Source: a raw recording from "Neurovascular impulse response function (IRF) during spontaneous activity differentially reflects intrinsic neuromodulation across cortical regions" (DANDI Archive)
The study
The authors use widefield imaging of dorsal cortex in awake, head-fixed mice to ask whether the coupling between spontaneous neuronal activity and haemodynamics depends on neuromodulation. Pupil size, whisking and body movement track arousal.

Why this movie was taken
It is one of many resting-state recordings, here a control in a female C57BL/6 mouse carrying a mutant GRAB-NE sensor designed not to respond to norepinephrine. No stimulus is given. Left panel: mutant GRAB-NE fluorescence (-3.0 to +3.4% dF/F). Right panel: total haemoglobin, i.e. blood volume, from reflectance (-4.7 to +3.8 uM). Both show the same field, with windows over both hemispheres, anterior up (possibly rotated or mirrored); black is outside the exposed cortex. Brightness is change from each pixel's clip median. The clip covers 54 s in 181 frames (about 0.3 s apart, alternate frames interpolated) of a 10 Hz recording. Body movement was raised at about 20-26 s and 46-48 s; pupil diameter was largest at 24-28 s. Fluorescence was corrected for haemoglobin absorption, but vessel artefacts can remain; motion and bleaching were not corrected. Single cells are not resolved; calcium is not shown; spatial scale is not recorded.

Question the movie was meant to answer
Does the signal of a sensor that should not detect norepinephrine change during spontaneous activity and movement, and how does it compare with blood volume?

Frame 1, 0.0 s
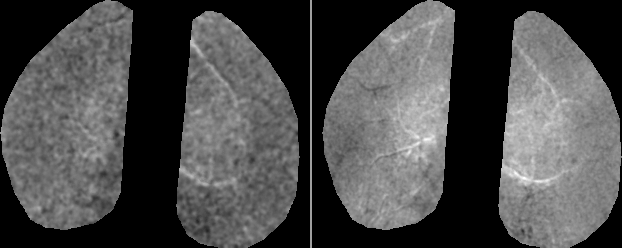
The dorsal cortex of an awake mouse is at rest here, with blood volume modestly above its clip median along the medial cortex of both hemispheres and close to or below it laterally. Haemoglobin rises most along branching surface vessels, including a long arc crossing the posterior part of one hemisphere. These vessels are probably dilated or fuller than usual, though one frame cannot separate arteries from veins.

Cortical blood volume is set by smooth muscle and pericytes, which respond to local neurons, astrocytes and neuromodulators. Locus coeruleus axons release norepinephrine throughout cortex during arousal; in other work it alters neuronal excitability and can constrict vessels. A working GRAB-NE sensor brightens when it binds norepinephrine. This mutant should not, so any change it shows must come from another source, such as blood absorption, motion, bleaching or tissue autofluorescence.

The mutant signal is mostly grainy and near its median, slightly higher medially and lower in posterior cortex. Its clearest structures follow the same vessels that are raised in haemoglobin, which points to imperfect haemoglobin correction rather than transmitter. The test comes when the mouse moves, from about 20 s: blood volume should respond, and the question is whether the mutant sensor does too.

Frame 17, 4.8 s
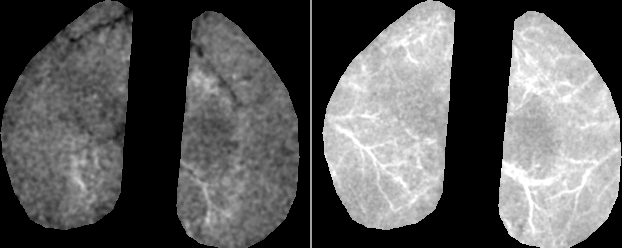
Arteries supplying both hemispheres are filling, probably by dilating, although the logged body movement has not begun. Haemoglobin first rises at about 2.4 s in a vessel tree entering from the lateral edge; by 4.8 s lateral, anterior and posterior trees stand out and the tissue between them is fuller too. The lateral trunks taper toward the midline, as middle cerebral artery branches do. A rounded medial patch of one hemisphere lags. Such a bilateral rise suggests a shared drive, perhaps spontaneous neural activity, a small arousal shift or vasomotion; calcium is not shown to decide.

The vessels raised at the start converge on the midline and are more likely veins, so "dilated" was probably the wrong word for them.

The mutant sensor shows no matching cortex-wide rise. Its vessel lines turn from positive to negative by 2.4 s, then posterior branches brighten along filling vessels, and its dim patch matches the lagging blood volume. Imperfect haemoglobin correction explains this better than norepinephrine.

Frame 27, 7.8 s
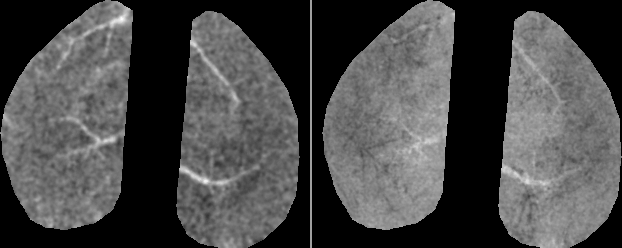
The cortex is passing its blood-volume rise from arteries to veins, and then emptying. The lateral arterial trees fade from 4.8 s and are nearly gone by 6.3 s, so their dilation was probably brief. Haemoglobin then builds in the trunks converging on the midline, peaking around 7.2 s, roughly 2 s behind the arteries. That order supports calling these vessels veins, which probably fill as extra blood drains through the capillaries. The lagging medial patch evens out by about 6.9 s. By 7.8 s tissue volume has fallen quickly, most laterally, while the veins stay raised but weaker.

The mutant sensor brightens in bands around the medial cortex at 6.9-7.2 s, then loses them. Its venous lines are clearest at 7.8 s, when venous haemoglobin is already declining. Transmitter would not outline veins, so this still points to imperfect haemoglobin correction; the delay perhaps reflects changing venous oxygenation, which total haemoglobin cannot show. The medial bands are less vessel-like, and their source is unclear.

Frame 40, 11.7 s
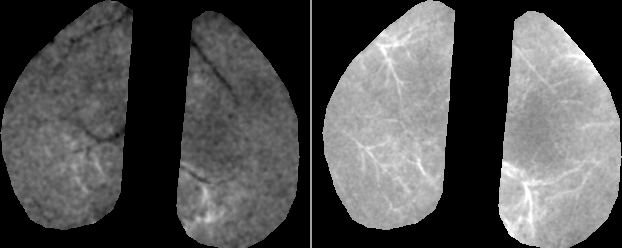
The cortical arteries narrow and then refill, starting a second blood-volume cycle before any logged movement. Haemoglobin falls along arterial branches from 8.4 s, and by 9.6 s their trees stand out below median in both hemispheres, probably from constriction. Volume then climbs quickly, first posteriorly and in one hemisphere, and by 11.7 s both arterial trees are full. The rounded medial patch lags again. Coming about 7 s after the last arterial filling, this fits slow vasomotion, though recurring neural or arousal drive remains possible.

The mutant sensor is not flat. It brightens broadly at 8.4 s while blood volume is low, then falls about 2% by 10.8 s as volume rises, with veins turning sharply negative before fading. By 11.4 s its background has regained 1.3% in 0.6 s although volume is still climbing, so residual absorption alone cannot set it, and so quick a return argues against metabolic autofluorescence. Posterior arterial branches brighten with filling, suggesting overcorrection there. The negative veins probably reflect poorly oxygenated blood after the low-flow phase.

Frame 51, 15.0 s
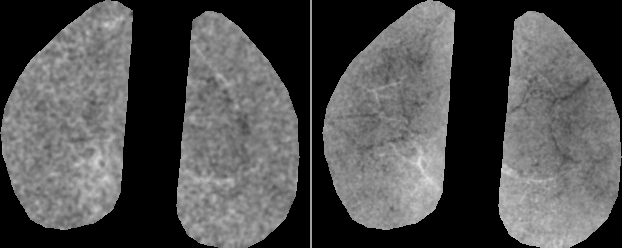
The cortex completes a second cycle of arterial filling, venous drainage and emptying, still before the logged movement. Arterial haemoglobin peaks around 12.3 s, then falls anteriorly first, while one posterolateral tree stays full until about 12.9 s. By 13.8 s the veins converging on the midline stand out instead, again trailing the arteries by 1-2 s. The lagging medial patch blends in by then. At 15.0 s arterial trees in both hemispheres are below median, probably constricted, and anterior tissue is low. A posteromedial branch has already refilled, with its surrounding tissue raised, so vessel territories are not locked together; local vasomotion or regional neural drive could explain that.

The mutant sensor brightens around 12.9-13.2 s, dims by 14.4 s with veins now positive, then rebounds broadly by 15.0 s. This dimming accompanies falling blood volume, unlike the earlier one, which weakens simple residual absorption as its cause. The rebound is 1.3% in 0.6 s and similar in both hemispheres, while tissue haemoglobin falls only about 0.3 uM. Neither slow metabolism nor blood volume explains that; a uniform optical or movement-related fluctuation is likelier, but unproven.

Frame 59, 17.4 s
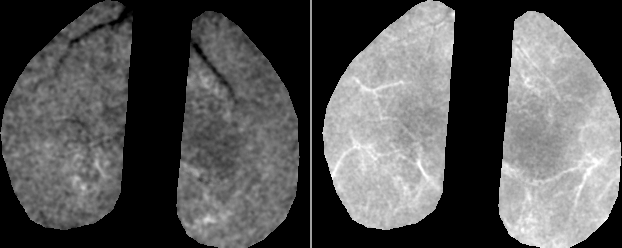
The cortex refills again, about 5 s after the last arterial peak and still before the main logged movement. Arterial trees stay below median until 15.3 s, lose their dark outline by 15.9 s, probably as they relax, and haemoglobin rises first anteromedially. Volume dips at 16.8 s as posterior trunks brighten, and by 17.4 s tissue in both hemispheres is well above median. The posterior arc fills too, so its arterial or venous identity is unsettled. The rounded medial patches lag again, most clearly in one hemisphere, suggesting a stable regional difference in neural drive or vascular timing. Whisking and body movement are slightly raised over 16-18 s, so a small arousal shift could join vasomotion in driving this filling.

The mutant sensor's overall level jumps by up to 1.6% between successive samples 0.6 s apart, in both hemispheres together, while blood volume does not; this is too erratic for vascular or transmitter dynamics. Its anterior veins darken most at 17.4 s, as in the previous refill, probably because oxygen-poor blood left by low flow is draining. Posterior branches brighten as they fill and the lagging patch stays dim, more consistent with overcorrection than with norepinephrine.

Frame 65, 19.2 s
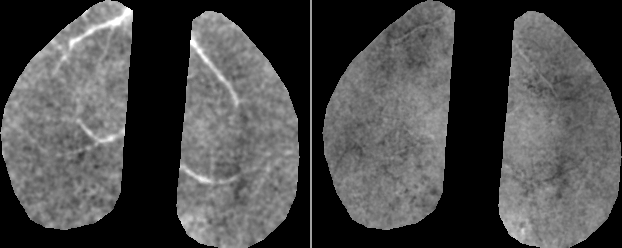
The cortex finishes a third cycle of filling, venous drainage and rapid emptying just before the logged movement. Arterial trees and tissue peak near 18.0 s; by 18.6 s haemoglobin stands out instead in vessels converging on the midline, and by 19.2 s lateral tissue and arterial branches are below median, probably from renewed constriction. The rounded medial patches fill late, by about 18.0 s, and medial tissue also empties late, so they seem delayed rather than unresponsive. The posterior arc's medial trunk persists into drainage, suggesting a vein, perhaps with an artery alongside.

The mutant sensor's anterior veins go from negative to strongly positive by 18.9-19.2 s, while their haemoglobin fades. Oxygen-rich blood reaching the veins after high flow probably explains this. Bands bordering the medial patches return at 17.7-18.3 s as these regions fill, tying them to vascular timing and perhaps overcorrection. The background dims around 18.6 s, then rebounds, without a clear norepinephrine-like pattern.

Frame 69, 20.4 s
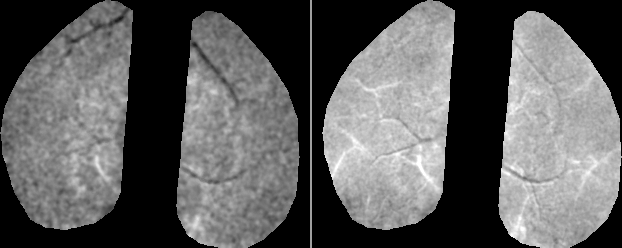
As logged movement begins, the surface veins abruptly empty and then the cortex refills. Vessels converging on the midline swing from slightly above median at 19.2 s to the darkest haemoglobin structures by 19.8 s. Earlier, veins trailed arteries by 1-2 s, so this looks imposed rather than ordinary drainage. In other mice, large midline veins also lose haemoglobin at locomotion onset before arteries fill, perhaps making space for incoming blood, although pressure was not measured there (PMC11931294). Raised intracranial pressure squeezing the veins is one possible cause and brain displacement another; this movie reports neither directly. The posterior arc empties with them, supporting a vein with an artery alongside.

By 20.4 s, arterial trees and tissue are well above median while veins still lag. This comes only about 2.4 s after the last arterial peak, breaking the earlier 5-7 s spacing and favouring movement or arousal over vasomotion alone.

The mutant sensor's background changes by only about 0.2%, well within its resting swings. Posteromedial tissue dims at 19.8 s as it loses blood; posterior veins turn negative by then and anterior ones by 20.4 s. This vessel-bound reversal fits haemodynamic residue or motion, not norepinephrine.

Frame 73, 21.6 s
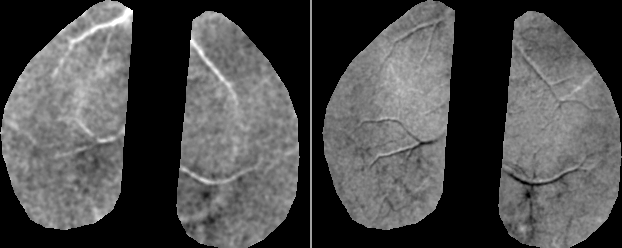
The moving mouse's cortex fills its veins and then loses its extra blood volume almost everywhere. The veins recover from dark to raised by 21.0 s, when tissue haemoglobin peaks and the posterior arterial trees are already fading. Within the next 0.6 s, posterior and lateral tissue and the convergent posterior vessels drop below median, while anteromedial tissue and one anterolateral branch hold on longer. This 2.3 uM fall is about as fast as the one between 7.2 and 7.8 s, before the main movement, so its speed alone does not require movement. Paired dark and light edges along the larger vessels do suggest brain displacement, which makes my claim of an artery beside the posterior arc's vein less secure.

In the mutant sensor, the veins reverse from negative to strongly positive by 21.3-21.6 s, as their haemoglobin falls. They brighten along their full width, so displacement alone is unlikely; oxygen-rich drainage mishandled by the correction fits better. The medial bands return around 20.7-21.0 s and posteromedial tissue then dims. The whole cortex also brightens by about 0.7% at 21.0 s and loses this by 21.6 s, a swing no larger than those at rest and too brief to resemble a norepinephrine transient.

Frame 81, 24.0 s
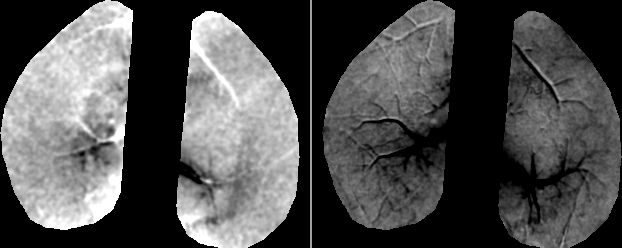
The moving mouse's cortex briefly refills medially, then its large veins empty far more deeply than at 19.8 s. By 22.5-22.8 s, fine medial branches and tissue are raised while lateral and posterior tissue lags, reversing the earlier medial delay. Veins converging on the midline darken again by 23.1 s, then strongly by 23.7 s, and the deficit spreads into neighbouring posteromedial tissue by 24.0 s. This is too focused on veins for arterial constriction alone. Pressure on the veins during body movement could explain it, but tissue displacement or defocus may create or widen the deficit.

The mutant sensor brightens across most of both hemispheres, in steps from about 0.4% at 22.2 s to 1.5% at 24.0 s, most at the posterior margins, as the pupil dilates. A working sensor's rise could be read as norepinephrine release. Undercorrected blood loss is a poor substitute, because within the cortex the tissue that keeps more blood is brighter and the posteromedial region losing most haemoglobin dims, as local overcorrection would produce. The broad rise therefore needs another source, such as movement, changed light collection or autofluorescence. In other mice, activity-independent GFP also changes at locomotion onset (PMC12119086).

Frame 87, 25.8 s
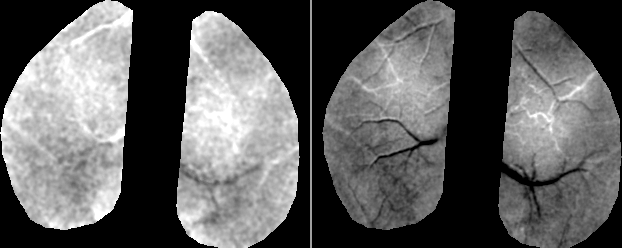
The moving mouse's cortex partly recovers from the posteromedial blood loss, but its large veins do not. Mean tissue haemoglobin rises by about 1 uM by 24.6 s yet stays below median, and the convergent posterior veins, though narrower in outline, remain strongly low through 25.8 s, unlike their quick refill around 20-21 s. The rapid release fits passing compression or displacement; continuing pressure, active narrowing or slow drainage could each hold the veins low.

Meanwhile arteries refill selectively. From 24.9 s anterolateral branches rise, and by 25.8 s a winding medial arterial network and its surrounding tissue are clearly full in one hemisphere, more weakly in the other, while posterior tissue stays low. In other mice, locomotion raises blood volume over limb somatosensory cortex but not frontal cortex (PMC6893036); this could be that response, about 5 s after movement began.

The mutant sensor's posteromedial dark patches vanish with the haemoglobin deficit, tying them to blood or motion. Its broad elevation climbs to about 1.9% at 25.8 s near peak pupil size, the highest so far, but its medial brightening at 25.5-25.8 s includes the filling vessels, which favours overcorrection there. The sustained background remains unexplained.

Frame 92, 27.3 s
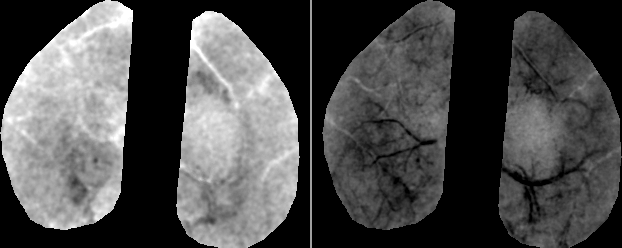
The mouse's cortex completes its medial arterial filling and then empties quickly as logged movement ends, near 26 s. The winding medial arteries peak around 26.4 s while posterior and lateral tissue refills and the convergent veins partly recover. These arteries are almost gone by 27.0 s, and tissue falls below median nearly everywhere. Arterial constriction probably contributes, but the return of strong venous deficits suggests pressure or brain displacement too.

One rounded medial patch stays full after its arteries fade, probably retaining blood in capillaries and small veins. It is the region that lagged before; its sharp border could reflect a cortical area or local contact with the window. A short raised segment beside the posterior arc's vein rises and fades with the arteries, reviving the neighbouring-artery idea.

The mutant sensor shows the same patch, and dims in adjacent anteromedial and posterior tissue losing most haemoglobin. Its veins brighten while low in haemoglobin, and its lateral elevation persists. This is haemodynamic patterning, probably overcorrection medially, rather than norepinephrine.

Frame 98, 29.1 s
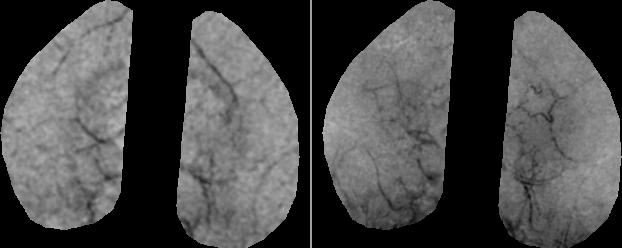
The cortex regains its blood volume after movement, while the medial arteries that had just filled swing into constriction. Tissue haemoglobin reaches its low at 27.6 s, then recovers, rising above median laterally by 29.1 s. The convergent veins refill later, after 28.2 s, consistent with drainage resuming. Meanwhile the winding medial arteries drop below median from about 27.9 s, are most sharply outlined at 28.8 s, and only begin to recover by 29.1 s. Their tissue also lags, and the patch that held its blood blends in. This is probably a post-dilation undershoot; lingering norepinephrine could contribute, but the mutant sensor cannot test that.

The mutant sensor's broad elevation declines over about 1.5 s, from 1.4% at 27.6 s to about 0.3% at 29.1 s, as blood recovers and peak pupil size ends. In a working sensor this could pass for norepinephrine clearance; here it must have another cause. Undercorrection fits the timing but not the pattern, since tissue with more blood remains the brighter. Its veins turn negative, the posterior arc before the anterior ones, again probably oxygen-poor drainage, and the constricted arteries now appear as dark lines, at about half their haemoglobin contrast, suggesting overcorrection.

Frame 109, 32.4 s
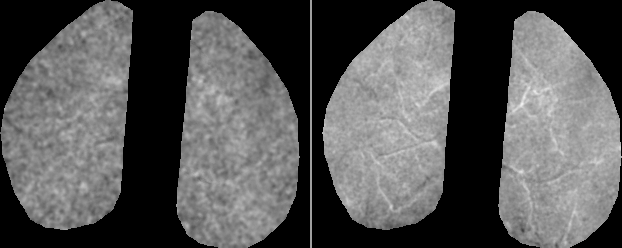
The cortical arteries, which had begun recovering at 29.1 s, narrow again and then refill after movement has ended. Their network loses more blood by 30.6 s as tissue volume falls widely, then blends in by 31.2 s and stands well above median by 31.8 s in one hemisphere, while the other lags. This second constriction makes a single post-dilation undershoot too simple. With about 5 s between arterial peaks, vasomotion has probably resumed, though waning arousal could shape it.

At 31.8 s the posterior arc's vein is still low beside a filled artery, so they are probably separate neighbouring vessels, although slight brain displacement may sharpen the contrast. The vein is recovering by 32.4 s, probably as arterial inflow reaches it.

The mutant sensor dims in bands bordering the medial patches at 30.6-31.2 s, having brightened there during earlier filling, which ties the bands to haemodynamics. Its constricted arteries are dark at 30.6 s. Its veins are strongly negative at 31.2-31.8 s, probably from oxygen-poor drainage, then almost vanish. The background rises about 0.7% by 31.2 s and stays slightly above median through 32.4 s, within its resting range, so no large norepinephrine-like rise appears.

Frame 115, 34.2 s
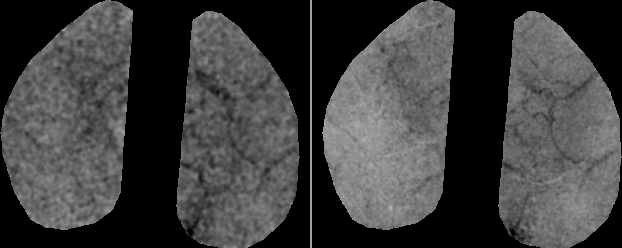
The cortex empties as its arteries narrow again, about 2 s after their last filling, and the two hemispheres lose blood unevenly. Anteromedial arteries lose their extra haemoglobin by 33.0 s while an anterolateral branch drops below median, and the constriction then spreads to the winding medial network by 33.9-34.2 s. Posterior branches stay raised until about 33.6 s while the convergent vein beside them remains low relative to its surroundings; since these branches filled with the arterial trees in earlier cycles, they are probably arteries constricting last rather than veins draining. At 34.2 s lateral and posterior tissue in one hemisphere is still near median, while its anteromedial tissue and nearly all of the other hemisphere are about 1 uM low. Resumed vasomotion with local timing fits; uneven neural drive could too.

The mutant sensor brightens by 33.6 s, then dims about 1.5% across cortex within 0.6 s. Its darkest lines again trace the constricted arteries and an emptied posteromedial trunk, probably through overcorrection. Yet it dims almost equally where blood volume barely falls, so motion or another uniform source contributes most. In a working sensor, this fall should not be taken for norepinephrine clearance.

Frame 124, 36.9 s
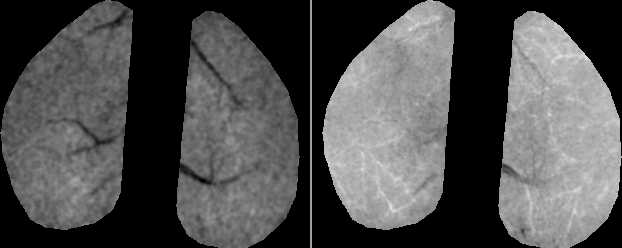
The arteries relax and refill about 5 s after their last peak, again without a clear bout of body movement, which supports resumed vasomotion. The winding medial network loses most of its dark outline by 34.8 s. Posterior trees fill by 35.1 s in one hemisphere, lateral tissue follows in the other by 35.4 s, and mean volume then hovers just below median; medial arteries rise above median only in the last 0.6 s. Medial tissue lags on both sides, as before.

The posterior arc's vein drops below median by 34.8 s and stays low while arteries fill. It is probably still draining the low-flow phase, though expanding arteries could also compress it. At 36.6 s, faint paired light and dark edges appear along the veins of one hemisphere, possibly a small brain shift.

In the mutant sensor, arterial dark lines give way to strongly negative veins, consistent with oxygen-poor drainage. The background dims until about 36.0 s as blood volume edges up, then partly recovers while volume continues upward. Absorption alone cannot explain that, and norepinephrine would not outline veins.

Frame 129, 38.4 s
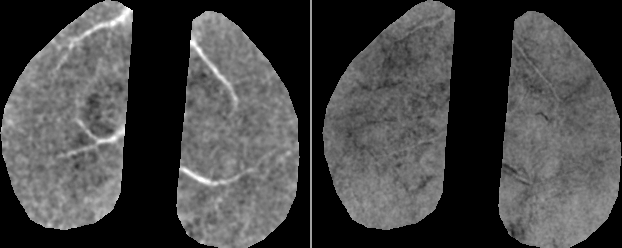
The cortex completes its arterial filling and empties within about a second, with only slight whisking and body movement. The winding medial arteries peak near 37.2 s, about 5 s after their last filling, with the opposite hemisphere weaker. There an anterolateral branch is already below median by 37.5 s, probably constricting, while posterior vessels stay full. Tissue then empties from the anterior and lateral sides, and by 38.4 s most of it is below median. One medial artery segment goes from full to dark between 37.8 and 38.4 s, probably actively narrowing. Mean haemoglobin falls 2.8 uM in that 0.6 s, the fastest drop so far; because whisking and the accelerometer are slightly raised, a small arousal shift or brain movement could add to arterial constriction.

The mutant sensor's veins flip from negative at 37.2 s to strongly positive by 38.4 s, consistent with oxygen-rich drainage. Its medial bands appear with filling and fade with emptying, but one medial patch then dims without a matching haemoglobin deficit, so its source is unresolved. Norepinephrine would not produce this venous reversal.

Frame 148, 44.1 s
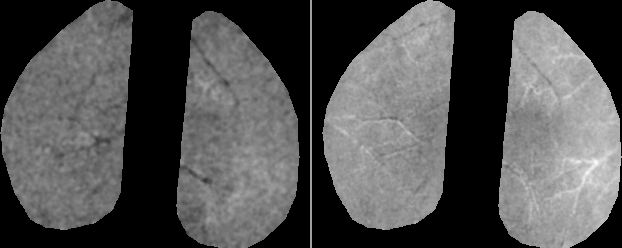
The cortex runs one short filling cycle and then a stronger one led by the lateral arteries, still before the second logged movement. Medial arteries and the convergent veins in one hemisphere are well below median at 39.3 s. By 40.2 s the winding medial arteries and their tissue have modestly refilled, only about 3 s after their last peak, and by 41.4 s they are dark again. Such a brief cycle makes a regular 5 s vasomotor rhythm less convincing; uneven neural or arousal drive may be pacing it.

Lateral arterial trees fill in both hemispheres by 43.2 s while medial arteries remain narrow. The filling then pauses at 43.8 s, most in the hemisphere whose lateral tissue had led, before resuming. By 44.1 s the other hemisphere's posterolateral tree is full and its anteromedial branches have joined, while the medial patch lags as before. Probably dilation reaches middle cerebral territories first.

The mutant sensor's veins turn from positive at 41.4 s to strongly negative by 42.6-43.2 s, then weaken, again fitting poorly oxygenated drainage. Its background is dimmest at 42.6 s and recovers steadily while volume rises, pauses and rises again, so absorption alone is insufficient and no sustained norepinephrine-like rise appears.

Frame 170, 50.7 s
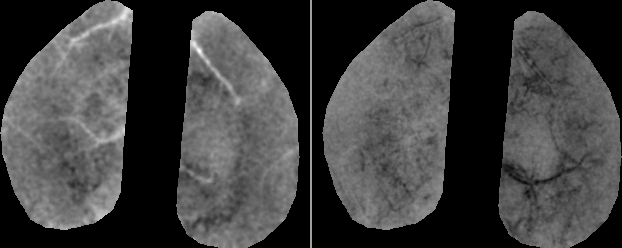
The cortex peaks at 44.4 s and dips by 45.6 s, then fills widely with the second movement and empties until arteries and veins are both depleted. As movement begins near 46.2 s, lateral tissue is full but medial tissue lags, and a few short medial vessels, probably arterial loops, are sharply low. By 47.4 s arteries, veins and tissue are full in both hemispheres, with whisking raised but no pupil dilation. The large veins fill rather than empty here, unlike at 19.8 s, so movement does not always squeeze them. Lateral tissue empties by 48.6 s while medial tissue stays full. The rounded patch again retains blood through 50.7 s, as after the first movement. By then the medial artery has narrowed, and the posterior arc's vein, falling since about 49.8 s, is deeply low.

The mutant sensor stays dim through 46.8 s although blood volume has already risen, then gains 1.3% by 47.4 s while mean volume is steady, with veins and medial bands brightest. It reaches only about 0.5%, inside its resting range and far below the 1.5-1.9% of the first movement, when the pupil dilated. Its veins stay positive while losing haemoglobin, consistent with oxygen-rich drainage.

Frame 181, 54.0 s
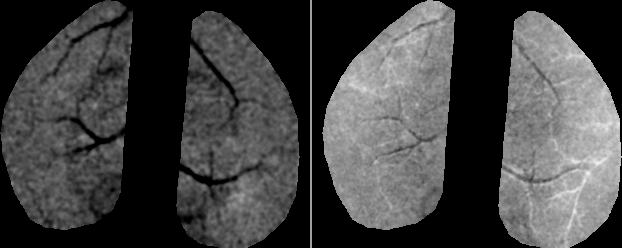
The cortex refills from its arteries in two steps after the second movement, with the veins regaining blood last. Blood volume is lowest near 51.6 s, with arteries and veins both sharply low. Lateral tissue then recovers, and lateral and posterior arterial trees fill by 52.8 s. Volume slips back at 53.4 s as a winding medial artery stays narrow, then lateral trees in both hemispheres are well filled by 54.0 s, with medial tissue lagging. The veins have recovered most of their deficit by then but remain below surrounding tissue; paired light and dark edges along them suggest that brain displacement sharpens this contrast. Relaxing arteries probably lead, and vasomotion or residual arousal could pace this.

The mutant sensor's posterior arc vein turns negative by 51.9 s, anterior veins by 52.8 s, and all are strongly negative at 54.0 s, again fitting oxygen-poor drainage. From 51.6 s its background runs opposite to blood volume, as undercorrected absorption would, yet bands bordering the medial patches darken where haemoglobin is low, suggesting local overcorrection. So this norepinephrine-insensitive sensor does change at rest and around movement, largely in vascular patterns; part of its background remains unexplained.

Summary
Cortical blood volume rises when arteries dilate, passes through capillaries into veins, and falls as arteries narrow. With little movement, this mouse's cortex repeats that cycle: lateral arterial trees fill near 4.8, 12 and 17.4-18.0 s, and veins converging on the midline follow 1-2 s later. Intervals range from about 2 to 7 s, so vasomotion is probably joined by uneven neural or arousal drive; calcium was not shown.

As the first movement begins, veins empty abruptly (19.8 s), then more deeply (23.4-24.0 s), through compression, displacement or another cause this movie cannot separate. Medial arteries fill by 25.8 s, then constrict by 28.8 s, and irregular cycling resumes. The second movement brings cortex-wide filling, veins included (47.4 s), then depletion of arteries and veins (51.6 s). By 54.0 s lateral arteries have refilled and veins have largely, not fully, recovered.

The mutant sensor changes throughout, marking veins, arteries and medial bands. It also shows sample-to-sample swings of up to 1.6% and one sustained elevation, 1.4-1.9% from 24.0 to 27.6 s, that fades by 29.4 s.

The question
The movie answers this clearly on one point: the mutant sensor changes, both at rest (17.4 s) and around movement (25.8 s). Its relation to blood volume differs by scale. Locally, tissue and arteries with more blood are nearly always brighter (median spatial correlation about 0.66; arteries darken when constricted at 28.8, 30.6 and 34.2 s), which favours overcorrection. Averaged over the cortex, the correlation is weak (-0.2) and inconsistent: the background is high during blood loss at 24.0 s but near median during a larger loss at 51.6 s. Undercorrected blood volume alone therefore cannot explain the elevation.

The elevation accompanies movement and the clip's only large pupil dilation; the second movement, without dilation, brings no comparable rise. In this clip and in single clips from two other mice with the same mutant, the 2 s average signal follows pupil diameter closely (r about 0.84-0.87), as a working GRAB-NE sensor does in another mouse (0.78). Following arousal is thus not enough to identify norepinephrine. In other work, widefield GRAB-NE responses resembled those of activity-independent GFP (PMC12119086). Motion, light collection and autofluorescence were not separated here.

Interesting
First, the mutant sensor's veins turn negative during refilling after low flow (17.4, 31.2, 54.0 s) and positive after high flow (18.6-19.2, 38.4 s), best about 2 s after arterial filling. They may report venous oxygenation that the correction mishandles, though vein volume also correlates with the signal (about 0.65) and displacement contributes at times. I am moderately to weakly confident; separate oxy- and deoxyhaemoglobin traces from these veins would test it.

Second, a rounded medial patch usually fills late and retains blood after movement (27.3, 50.7 s). It could be limb somatosensory cortex, where locomotion raises blood volume in other mice (PMC6893036), an arterial border zone, or local window contact. Atlas registration, calcium imaging and repeat sessions would help.

Third, convergent veins empty within about 0.6 s as movement begins (19.8 s) and stay low while medial arteries fill (25.8 s). The same mouse shows a similar sequence during movement in another clip, and other mice lose haemoglobin from large draining veins at locomotion onset (PMC11931294). Muscle-driven pressure could compress them, but confidence in that cause is low, because veins fill with the second movement and are also low at rest (31.2 s). Intracranial pressure recording with vein-diameter measurements and motion tracking would separate compression, displacement and drainage.

